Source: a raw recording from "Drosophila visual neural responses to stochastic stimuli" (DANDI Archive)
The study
The authors image neurons of the motion-detection circuit in the optic lobe of living Drosophila by two-photon microscopy while the flies view visual stimuli. They alter ion channel expression in single cell types to ask how the timing of excitatory and inhibitory inputs sets the speed tuning of motion detection.

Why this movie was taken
It is one recording of many, from a control female with no manipulation listed (Mi4_GC6f); other flies in the collection carry RNAi against the calcium channel cacophony in Mi4. Mi4 neurons, inhibitory medulla inputs to the direction-selective T4 cells, carry GCaMP6f (brighter when calcium rises; 930 nm excitation). One fluorescence panel. The clip runs 0 to 59.69 s in 195 frames, about 0.31 s apart, each averaging 4 raw frames (2845-3624 of 10105), so faster changes are blurred. Times assume 13 Hz; the series header says 3 Hz, taken to be an error. Frames appear already motion-corrected, which can leave black margins and jumps. Smoothing 1 px, fixed contrast, gamma 0.9, enlarged 2x; bleaching not corrected. Scale and stimulus times are not recorded; the picture may be rotated or mirrored. Horizontal stripes or uniform flicker are probably stray stimulus light. The clip was not chosen for its content and may be uneventful.

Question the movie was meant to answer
Does Mi4 calcium fluorescence change over time during a visual-stimulus session and, if so, where and with what time course?

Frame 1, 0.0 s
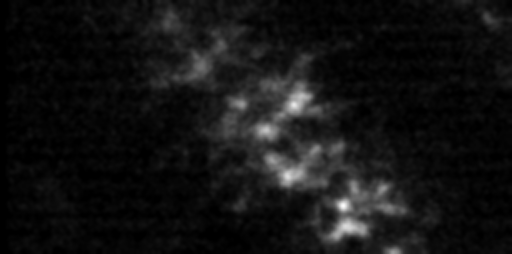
Mi4 neurons repeat once per column across the fly's medulla, so each one samples roughly one point of visual space. From other work, they depolarise in a graded, rather sustained way when their point brightens, driven largely by lamina-derived ON input such as L5. They release GABA in layer M10 onto the dendrites of T4, where slow inhibition on one side, set against faster excitation from Mi1 and Tm3, helps make T4 direction-selective and tunes it to speed. Depolarisation opens voltage-gated calcium channels, including cacophony at release sites, so GCaMP6f here reports calcium tied to both activity and transmitter release. This control fly shows the unmanipulated state against which cacophony knockdown can be compared.

At the start, GCaMP6f lights a diagonal band of separate, lumpy clusters with short side branches, which fits neighbouring Mi4 arbors cut across a single medulla layer, probably their terminals in M10, though the layer is not marked. The brightest spots may be varicosities or thick neurites, and the dark gaps are presumably unlabelled partners. Clusters toward one end of the band are dimmer, but expression, focus or calcium could each explain that. With no baseline, this frame cannot tell resting calcium from a response; only changes over time will.

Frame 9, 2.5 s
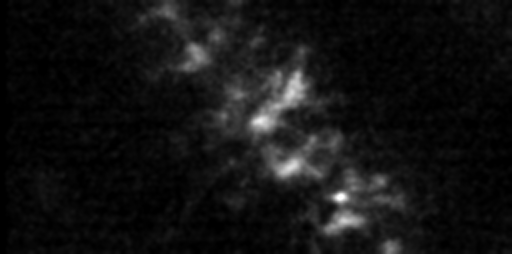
The Mi4 terminals show no clear calcium event over these 2.5 s; the tissue itself is moving. All the clusters shift together by a small amount, and their outlines change with position. The neurite joining two varicosities mid-band thickens at 0.3 s, thins by 1.5 s and is thick again at 2.5 s, while the side branches of the next cluster fade and return out of step with it. Calcium entry would brighten an arbor in place, so this reversible exchange fits the brain rocking slightly through the focal plane, probably driven by muscle contractions in the living fly. The smearing of every terminal at 2.2 s also reads as movement within the averaged frames, not a synchronous drop in calcium.

The persistent glow of the same varicosities fits steady calcium, perhaps tonic activity in these graded neurons, but reporter-dense swellings would look alike. A small response in one column could be hidden by this motion.

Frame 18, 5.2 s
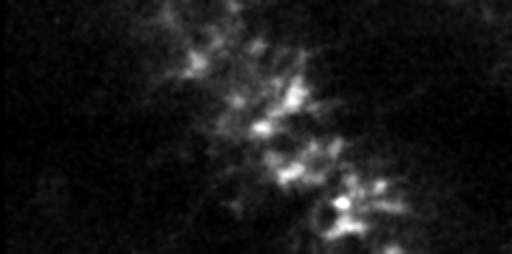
The Mi4 terminals brighten together over this interval, which looks like the start of a shared calcium rise, though movement still rides on it. Between 2.5 and 5.2 s, fluorescence summed over whole arbors grows by about half in the cluster around the compact varicosity, by a third in the mid-band arbor and by a fifth in the arbor next to it. The climb is unsteady, with dips at 3.4 and 4.3 s, and the gaps between the arbors stay dark. Faint stripes, probably stray stimulus light, fade at about 2.5 to 2.8 s, just before the rise, so the visual scene may have changed.

From 4.3 to 5.2 s the outlines hold better than during the earlier rocking, which favours calcium entering the arbors. A rise shared by neighbouring columns would fit a stimulus covering a wide area, or a common change in the fly's state. The alternative is a steadier brain settling into better focus: side branches of the mid-band arbor also sharpen. A graded, sustained Mi4 response should outlast these few frames, whereas a focus change should reverse with the next movement.

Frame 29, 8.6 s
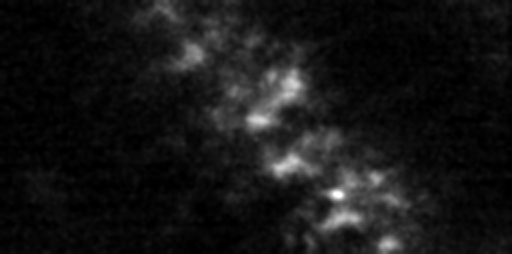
The shared rise in the Mi4 terminals does grow a little further and then subsides, as a modest graded calcium response could. After a short dip at 5.5 to 5.8 s, the whole-arbor signal is at its highest so far between 6.2 and 6.8 s. It then drops by roughly a tenth or more at 7.1 s while the arbors keep the same outlines and the row hardly moves, and it has only partly recovered when faint stripes, probably stray stimulus light, return at about 7.7 s. That first drop is hard to blame on depth.

The later fade is less clear. By 8.6 s the whole row has shifted, the side branches of the mid-band arbor have blurred, and the terminal at the end of the row has come further into view, so part of the remaining fall, to about 10 to 20% below the peak, probably reflects a different plane. The compact varicosity still looks brightest, but it sits close to the top of the display range, so its apparent steadiness says little about its calcium. No column brightens or dims alone, which points to a shared influence more than a local visual response.

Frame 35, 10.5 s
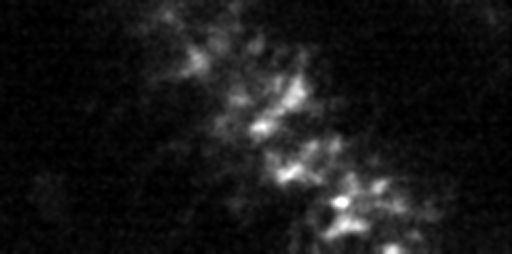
The Mi4 terminals blur with movement and then brighten together, so a modest shared calcium rise is again possible. To 9.2 s the arbors soften while their summed signal hardly falls, so that fading is light smeared by the moving brain rather than lost calcium. From 9.2 to 10.5 s the total then grows by about 13 to 17% in every arbor. As it does, the row shifts, the blurred side branches of the mid-band arbor resolve into two distinct fingers, and the compact varicosity looks rounder and larger, so a better-placed plane could account for some of the gain.

Calcium entry could brighten thin branches that were barely visible, but it would not displace the row. This rise also comes while the stray-light stripes are still present, unlike the one that followed their fading, so it does not obviously follow the stimulus. The brief dips so far mostly match twitches of the tissue and are a poor guide to any slower stimulus-locked rhythm. No terminal departs clearly from its neighbours, as a response confined to one column should.

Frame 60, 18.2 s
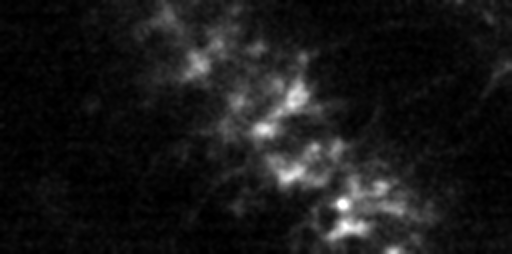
The Mi4 terminals lose brightness together and then regain it abruptly, the best evidence so far for a shared calcium rise. By 12.3 to 13.8 s the summed signal of each arbor has fallen to about 10% below its usual level. Between 13.8 and 14.5 s it jumps by about 16% in the arbor adjoining the mid-band one and by about 30% in the mid-band arbor and the varicosity cluster. It stays mostly high to 17.5 s, apart from a dip at 16.0 s. The stray-light stripes fade at 12.9 s, about a second before the jump, and return near 17.8 s, so a change in the visual scene could drive it.

Shapes also change: at 12.9 s one shoulder of the mid-band arbor stands out, and two distinct fingers are seen at 18.2 s, so the plane shifts as well. Yet 12.9 and 14.5 s show nearly the same pattern of branches at very different brightness, which depth alone should not do. At 16.9 s the cluster with the compact varicosity brightens most; the stretched varicosity and soft outlines leave movement as a partial cause. Because all columns join in, the drive is probably a wide-field stimulus or the fly's state.

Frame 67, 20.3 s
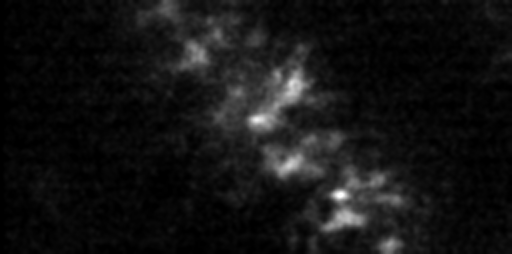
The Mi4 terminals dim together by a fifth to nearly a third, and the fall begins too early for brain movement to explain all of it. To 19.1 s the arbors stay bright and well resolved, and a thin labelled loop beside the compact varicosity is clear, probably a fine neurite curving around an unlabelled profile. At 19.4 s every arbor loses about 12 to 15% of its summed signal in a single frame, although outlines and position barely change, and the loss persists at 19.7 s. A shared fall in calcium fits this step, and GCaMP6f is fast enough to follow it. It comes about a second and a half after the stray-light stripes returned.

By 20.3 s the loop and the two fingers are faint, the row has shifted and the end terminal has come further into view, so a change of plane adds to the later dimming, in which thin neurites drop out more readily than thick swellings. The compact varicosity seems spared, but it is near the top of the display range and would hide a moderate fall. No column responds clearly on its own.

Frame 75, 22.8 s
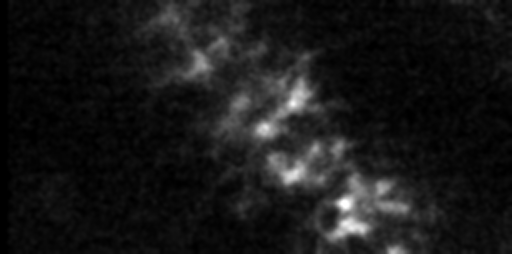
The Mi4 terminals recover much of their brightness before the row shifts back, so the preceding dimming was not only a change of plane. By 21.5 s the summed signal has grown by about a quarter in the mid-band arbor and the varicosity cluster, and by less in the adjoining arbor, while the row is still displaced and shows much the same view as at 20.3 s. A shared calcium recovery fits this better than returning focus, though the arbors also sharpen between 21.2 and 21.5 s, so steadier tissue may help.

The fine processes follow the movement. By 22.8 s the row has shifted back, the mid-band arbor's two fingers and the thin loop beside the compact varicosity have returned, and the end terminal has moved partly out of view. The thick swelling of the adjoining arbor looks rounder and no brighter as these thin branches reappear, as expected when the focal plane moves rather than when calcium rises throughout the cell. Brightness and shape therefore seem to change partly on their own schedules. No column yet shows a clear, independent visual response.

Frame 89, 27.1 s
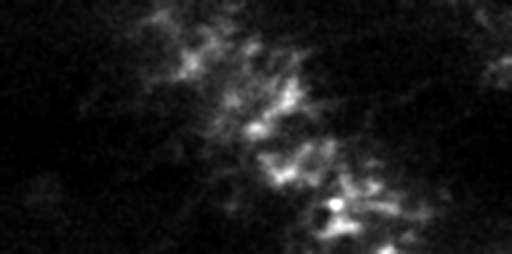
The Mi4 terminals pass through a second view and back again, and on top of that movement they brighten together. From 24.3 to 25.5 s the mid-band arbor's shoulder stands out while its fingers weaken or merge into a loop, much as at 12.9 s, and a fine neurite appears running away from the neighbouring arbor. By 26.5 s the base of the mid-band arbor and its fingers are prominent again, the shoulder is weaker and the neurite has nearly gone. The repeated pairing of the same shapes fits two depths through the same cells; calcium would have to move in opposite directions within one arbor.

The overall signal follows another course. It dips at 24.3 to 24.6 s and by 25.5 to 25.8 s has gained about 10 to 20% in each arbor while the second view is still held. It stays high after the view reverses, and the varicosity cluster climbs further to 27.1 s. A calcium rise shared by the columns would do this. It comes while the stray-light stripes are absent, as did the rises after 2.5 and 13.8 s, so the visual scene may be driving it.

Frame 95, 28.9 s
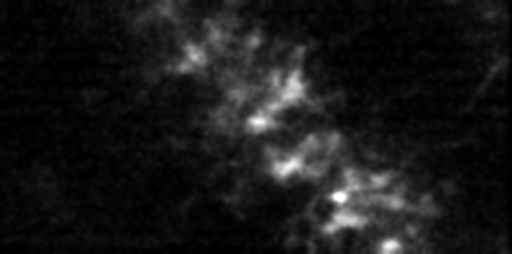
The Mi4 terminals stay fairly bright through an abrupt change of view, so their brightness and their depth are partly separate. From 27.4 to 28.0 s the mid-band arbor and the adjoining one fade a little while outlines stay nearly fixed, and by 28.6 s some of that returns. The cluster around the compact varicosity hardly changes and remains well above its usual level. The stray-light stripes return at about 27.7 s without any immediate large fall.

Between 28.6 and 28.9 s the row shifts and the end terminal comes further into view. The mid-band arbor's shoulder and fingers and the loop beside the compact varicosity soften, yet the arbor's thick base and the neighbour's swelling stay bright. The separate process beyond the row loses its swelling, leaving only a thin neurite. The pattern closely resembles 20.3 s, so the brain has probably returned to a similar depth. However, the mid-band arbor is now about a quarter brighter than it was then, and the varicosity cluster about 40% brighter. Calcium that is higher now than at 20.3 s would explain this, where depth alone would not.

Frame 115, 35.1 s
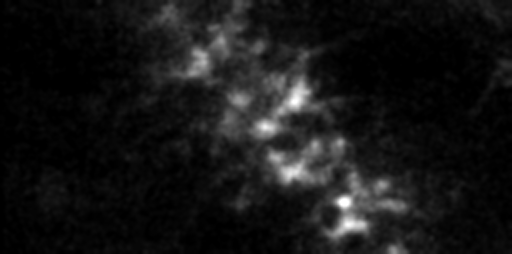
The Mi4 terminals give one of the clearest shared signal changes so far: a peak at 29.2 to 29.5 s, then a fall of about a quarter in the mid-band and adjoining arbors and a third in the varicosity cluster by 30.5 s. The row sits in the same place and shows the same view before and after, so calcium falling in all the visible columns fits better than movement. The fall comes about two seconds after the stray-light stripes returned, as a slow response to a changed scene might.

Movement then dominates. By 31.1 s the mid-band arbor's shoulder stands out and its fingers join a thin ring, as in the second view, and the mid-band arbors brighten more than the varicosity. At 32.0 s every terminal is dim and its fine branches are smeared, which points to rapid brain movement within the averaged frames more than a brief calcium fall. Brightness returns by 32.9 to 33.2 s, as the stripes fade again, while thin branches sharpen more slowly. By 35.1 s the shoulder and fingers are visible together, suggesting an intermediate depth, and the varicosity cluster remains dimmer than at 29 s.

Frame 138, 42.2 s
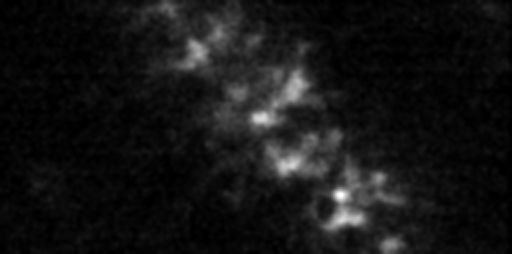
The Mi4 terminals brighten and then dim together for several seconds, and the low state outlasts a full change of view, so a shared calcium fall is now the better reading. After a soft, dim moment at 36.3 s, nearly the whole row is bright and crisp at 36.9 to 37.5 s; the mid-band arbor's shoulder stands out and its fingers form a thin fork and ring. The stray-light stripes return at about 37.8 s. By 39.1 s every arbor is dimmer, and at 39.7 s a closely matching shoulder and fork return with about a quarter less signal in the mid-band and adjoining arbors and a third less in the varicosity cluster.

The loop and ring are fainter as well, so slightly different depth or steadiness may contribute. But the signal stays low from 39.1 to 41.2 s while the row moves from the second view back to the first, even as the compact varicosity looks round again by 40.9 s. Depth should have changed the brightness along the way. A short gain at 41.5 s does not last, and by 42.2 s the row has shifted and the end terminal has come further into view.

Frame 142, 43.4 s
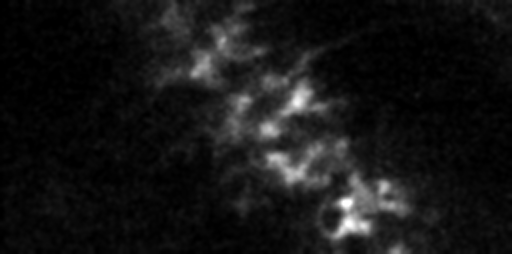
The Mi4 terminals drift to the second depth over about a second and then brighten within that view, so movement comes first and a shared calcium rise may follow. The mid-band arbor's base dims slightly from 42.5 to 42.8 s while its shoulder gains strength by 43.1 s. In the neighbouring arbor, one swelling weakens as the other ends up brighter and sprouts a visible side twig. The fine neurite running away from the row is barely traceable at 43.1 s and clear at 43.4 s, as the end terminal slips partly out of view. These graded exchanges suggest a slow tilt or sinking of the tissue rather than a sudden twitch.

The change of view brings no general brightening by 43.1 s. In the last step, with the balance of shoulder and base already settled, the summed signal grows by about a tenth in the mid-band and adjoining arbors and by a fifth in the varicosity cluster. The stray-light stripes fade at about the same moment. Calcium entering all these columns could explain the step, but outlines also sharpen, and one frame cannot show whether it lasts.

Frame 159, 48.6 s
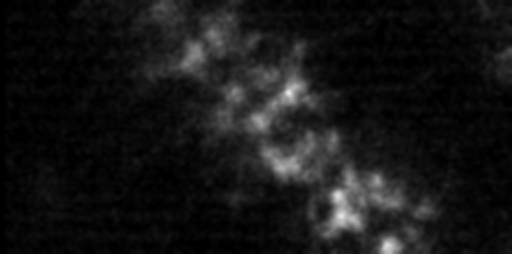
The Mi4 terminals hold a raised signal for about four seconds while the tissue moves in and out of the second depth, which fits a sustained calcium response shared by the columns. The view is not steady: it falls back toward the first at 44.0 s, goes deepest into the second at 45.8 s, when the neurite leaving the neighbouring arbor and the mid-band arbor's shoulder are strongest, and is intermediate at 46.5 to 47.4 s. Through all this, summed fluorescence averages about 15 to 20% above its level at 42.8 to 43.1 s in the mid-band and adjoining arbors, and about 30% above in the varicosity cluster. It is highest at 47.1 to 47.4 s. The stray-light stripes are absent throughout.

Within this raised state, the compact varicosity and the neighbouring arbor's smaller swelling dim at 45.2 s as the shoulder stays bright, an exchange of shapes that needs only movement. By 48.0 s, as the stripes return, every arbor has lost more than a tenth of its peak signal. At 48.3 to 48.6 s the row shifts and softens, the long neurite is lost and the end terminal comes further into view, so movement and blur account for some of the later dimming.

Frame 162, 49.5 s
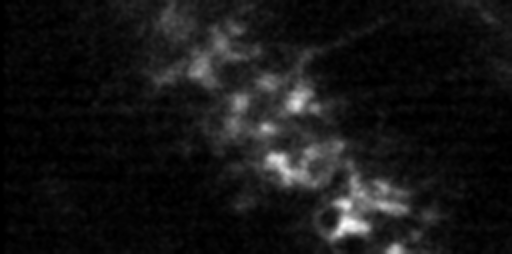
The Mi4 terminals sharpen and return to the second depth in under a second, again without a clear calcium response. The row resolves almost at once at 48.9 s, when the compact varicosity brightens strongly and the fine neurite begins to reappear, so motion blur probably explains much of the softness at 48.6 s. A brief calcium rise in the varicosity is possible, but nearby outlines sharpen in the same step.

A slower exchange follows. By 49.5 s the mid-band arbor's shoulder outshines its base, its fingers have joined into a ring, the loop beside the varicosity is clear, and the neurite extends well away from the row. Meanwhile the link between the neighbouring arbor's swellings is lost and the end terminal slips partly out of view. The varicosity flattens and dims from 49.2 to 49.5 s while the branched arbor beside it stays bright. This fits a shallower cut through the swelling, and suggests that its 45.2 s dip was also largely a depth effect.

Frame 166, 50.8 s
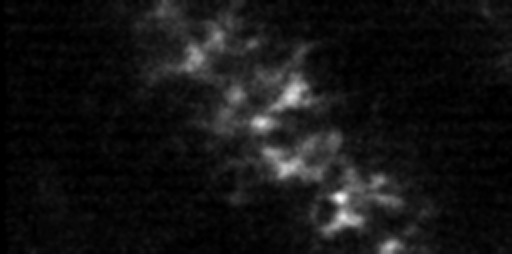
The Mi4 terminals slide back out of the second depth over about a second and, as they do, lose signal together, so a shared calcium fall may accompany the movement. Little changes to 49.8 s. By 50.2 s the mid-band arbor's shoulder is fading as its base gains strength, and by 50.5 s its ring has opened into two fingers. Over the same steps, the neighbouring arbor's smaller swelling brightens and its link to the larger one returns, while the long neurite shortens to a stub by 50.8 s. Such opposite changes within one arbor need tissue movement.

The compact varicosity becomes round by 50.2 s while the branched arbor beside it weakens, which supports the idea of a shallower cut through the swelling at 49.5 s. If that exchange were all, the cluster's total should hardly alter. Instead it falls by about a fifth from 49.8 to 50.8 s, as does the mid-band arbor, with a smaller loss in the neighbour. The row is not badly blurred at 50.5 s, so smearing does not explain it. Lower calcium across the columns fits, in the same stray-light state as the fall after 29.5 s, but the change of depth prevents certainty.

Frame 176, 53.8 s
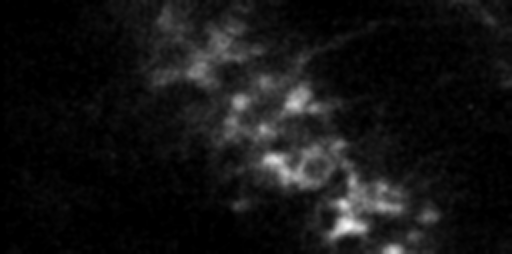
The Mi4 terminals remain dim for two seconds and then brighten together, and an excursion toward the second depth in each state shows that depth alone does not set their brightness. At 51.7 s the mid-band arbor's shoulder brightens, its fingers begin to close into a ring and the long neurite faintly appears, yet the summed signal of the arbors scarcely changes. By 52.3 s this has reversed, and the signal is still low at 52.9 s, when the stray-light stripes have faded.

From 52.9 to 53.5 s the total grows by about 40% in the varicosity cluster, and by about a fifth in the mid-band and neighbouring arbors. By 53.8 s the shoulder, a complete ring and the long neurite are all clear, and part of that gain has been lost. The row softens at 53.2 s, so movement is involved, but at 53.5 s the varicosity cluster is over a third brighter than at the similar view of 51.7 s. Calcium entering the columns when the scene changes would explain this. The compact varicosity itself dims on both excursions, which fits a shallower cut through it. The ring probably wraps an unlabelled profile, perhaps a synaptic partner.

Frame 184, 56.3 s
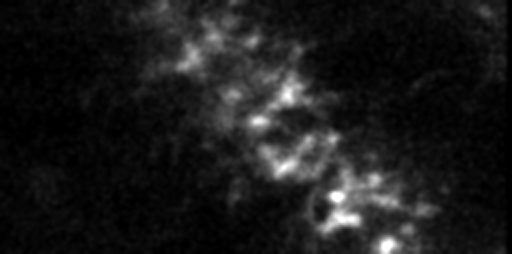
The Mi4 terminals reach their brightest state of the recording so far, most likely a calcium rise shared by neighbouring columns, while the tissue rocks beneath it. From 54.2 to 55.7 s the summed signal grows by roughly a tenth to a fifth in the mid-band and neighbouring arbors and by more than a quarter in the varicosity cluster. The view meanwhile moves toward the second depth: the compact varicosity and the neighbouring arbor's smaller swelling are strong at 54.2 s, and by 55.4 s the long neurite is fully traced and the smaller swelling is weaker. The stray-light stripes are absent.

The row softens at 56.0 s, probably through motion within the averaged frames, and at 56.3 s the mid-band arbor's base outshines its shoulder and only a stub of the neurite remains, as the end terminal comes further into view. This is close to the view of 52.3 to 52.9 s, yet the neighbouring arbor is now about a quarter brighter, the mid-band arbor about a third and the varicosity cluster about two thirds. A small difference in depth could contribute, since extra processes beyond the cluster are also visible, but higher calcium is the simpler explanation for so wide a change.

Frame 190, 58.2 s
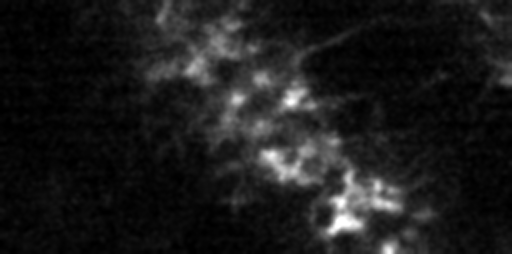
The Mi4 terminals stay bright as they hold near the first depth for about a second and then slide into the second, so the raised calcium signal probably persists across both views. From 56.3 to 57.2 s, the compact varicosity stays round and bright, and the mid-band arbor's base and two fingers barely change. GCaMP6f can decay within a few hundred milliseconds, so this plateau argues against a single brief calcium burst and fits a sustained, graded Mi4 response.

The long neurite begins to emerge at 57.5 s, before the larger exchange. By 57.8 s the mid-band shoulder is brightening while the varicosity shrinks, and by 58.2 s the neurite is fully traced and the fingers have closed into a ring. The neighbouring arbor's smaller swelling has nearly gone as a rounded swelling appears beside that arbor, repeating the pairing at 53.8 s; that exchange is tissue movement. Throughout it, the summed signal of the mid-band and neighbouring arbors stays within a few per cent of its plateau and the varicosity cluster eases down by less than a tenth. The stray-light stripes return only at about 58.2 s.

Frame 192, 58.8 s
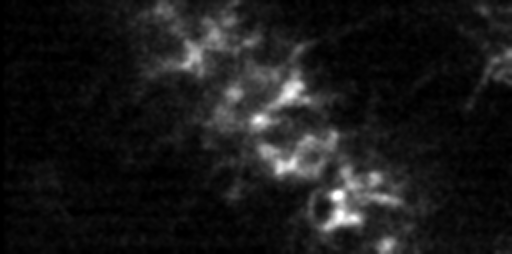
The Mi4 terminals slide back out of the second depth within about 0.6 s, retracing their recent entry, so the changing shapes are again tissue movement. By 58.5 s the compact varicosity has tightened into a bright round spot and the neighbouring arbor's smaller swelling is returning as the rounded swelling beside it fades, yet the long neurite is still traced. Only at 58.8 s does that neurite shorten to a stub, while the mid-band shoulder falls below its base and the link between the neighbour's swellings reappears. The neurite came into view first at 57.5 s and now leaves last, as expected if the same depths are crossed in reverse; calcium would have no reason to follow that order.

The overall signal hardly follows this exchange in the mid-band and neighbouring arbors, which stay bright. The varicosity cluster loses about an eighth of its total from 58.2 to 58.8 s as the branched arbor beside the varicosity thins and dims. That loss starts soon after the stray-light stripes return, so falling calcium there is possible, but the shift in view could do as much.

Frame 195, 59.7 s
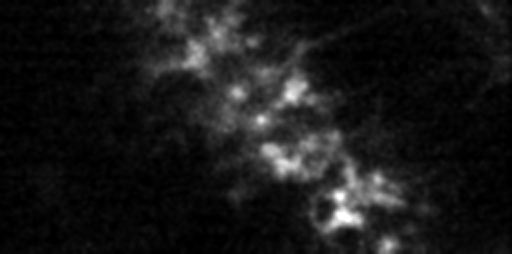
The Mi4 terminals end the clip still fairly bright and starting another slide toward the second depth, with little change in overall signal over this last second. By 59.4 s the mid-band arbor's shoulder is brightening and the separate process beyond the row is fading. At 59.7 s the shoulder rivals its base, the long neurite is faintly traceable again, and the compact varicosity and the neighbouring arbor's smaller swelling have shrunk while the branched arbor stays bright. The mid-band ring blurs instead of sharpening, so the plane is probably intermediate or the brain was moving within the averaged frames.

Over the minute, two things vary. The tissue moves between two views, and the whole row brightens and dims with a period close to 10 s, tending to rise for about 5 s after the stray-light stripes fade and to fall after they return. The matching period suggests a Mi4 calcium response shared across columns and locked to the stimulus. The row's position also follows the same period weakly, so stimulus-driven movement may contribute. Without a stimulus record or a calcium-independent marker, the response is probable rather than proven.

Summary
Mi4 neurons repeat in each medulla column. In other work they receive ON input through L1 and L5 and supply GABAergic synapses at the base of T4 dendrites (PMC5435463), with sustained responses to light steps (PMC12672718). Calcium entry couples their depolarisation to release, and GCaMP6f reports it. Here a row of Mi4 arbors, probably terminals in M10, does two things at once. The brain moves between two views of the same cells: in one, the mid-band base and two fingers dominate (18.2 s); in the other, a shoulder, a ring of fingers and a long neurite appear (49.5, 53.8, 58.2 s). Independently for the most part, the whole row brightens and dims about every 10 s. It is bright near 6.5, 14.5 to 19, 25.5 to 29.5, 37, 47 and 54 to 58 s, and dim near 12.5, 20, 30.5, 39 to 41 and 50.5 to 53 s. Stripes of stray light, probably from the stimulus, alternate on and off every 5 s with the same period. The signal tends to rise while they are absent and fall after they return.

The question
Yes, Mi4 fluorescence changes over time, and calcium is probably a large part of it. The change is shared by all the visible arbors and strongest in the cluster around the compact varicosity: the average 10 s swing is about 15% from trough to peak in the others and nearly 30% there, and single cycles are larger. Depth alone fits poorly. The row loses a quarter to a third of its signal from 29.2 to 30.5 s without changing place or view; it is dim from 39.1 to 41.2 s and bright from 56.6 to 58.2 s while crossing both views; and at similar views 56.3 s is a quarter to two thirds brighter than 52.3 to 52.9 s. The rhythm weakens but remains when view and displacement are accounted for. Its usual course is a climb over about 4 to 5 s after the stripes fade and a fall over the next few seconds, with irregular cycles and some rises outside this pattern (10.5, 21.5 s). The row's position also follows the 10 s period weakly, so stimulus-driven movement is not excluded, and what the two scenes were is unknown. Another control varied at about 10 s too, but with the opposite relation to the stripes; a third control and one cacophony knockdown showed the stripes without a clear rhythm.

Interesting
First, all the columns rise and fall together, although each Mi4 samples its own point in space. A wide-field stimulus, or a change in the fly's state at each switch of scene, would do this. I am fairly sure the change is shared, less sure that it is all calcium. Repeating the recording with a calcium-independent red marker and stored stimulus times would test it.

Second, the varicosity cluster swings most, and thin processes beyond it brighten even more strongly in proportion. They may have low resting calcium and a larger response, or a second tilt of the tissue may bring them into focus. The compact varicosity itself looks steady partly because it nears the display limit. Volumetric imaging, with unclipped intensities, would separate these.

Third, fine processes form rings around unlabelled profiles, and a long neurite leaves the row in the second view (49.5, 58.2 s). Mi4 may wrap T4 dendrites or other partners, while the neurite could be a Mi4 process or an off-target cell. I am confident of the shapes, not the identities. Sparse Mi4 labelling with T4 in another colour, or connectome comparison, would test this.

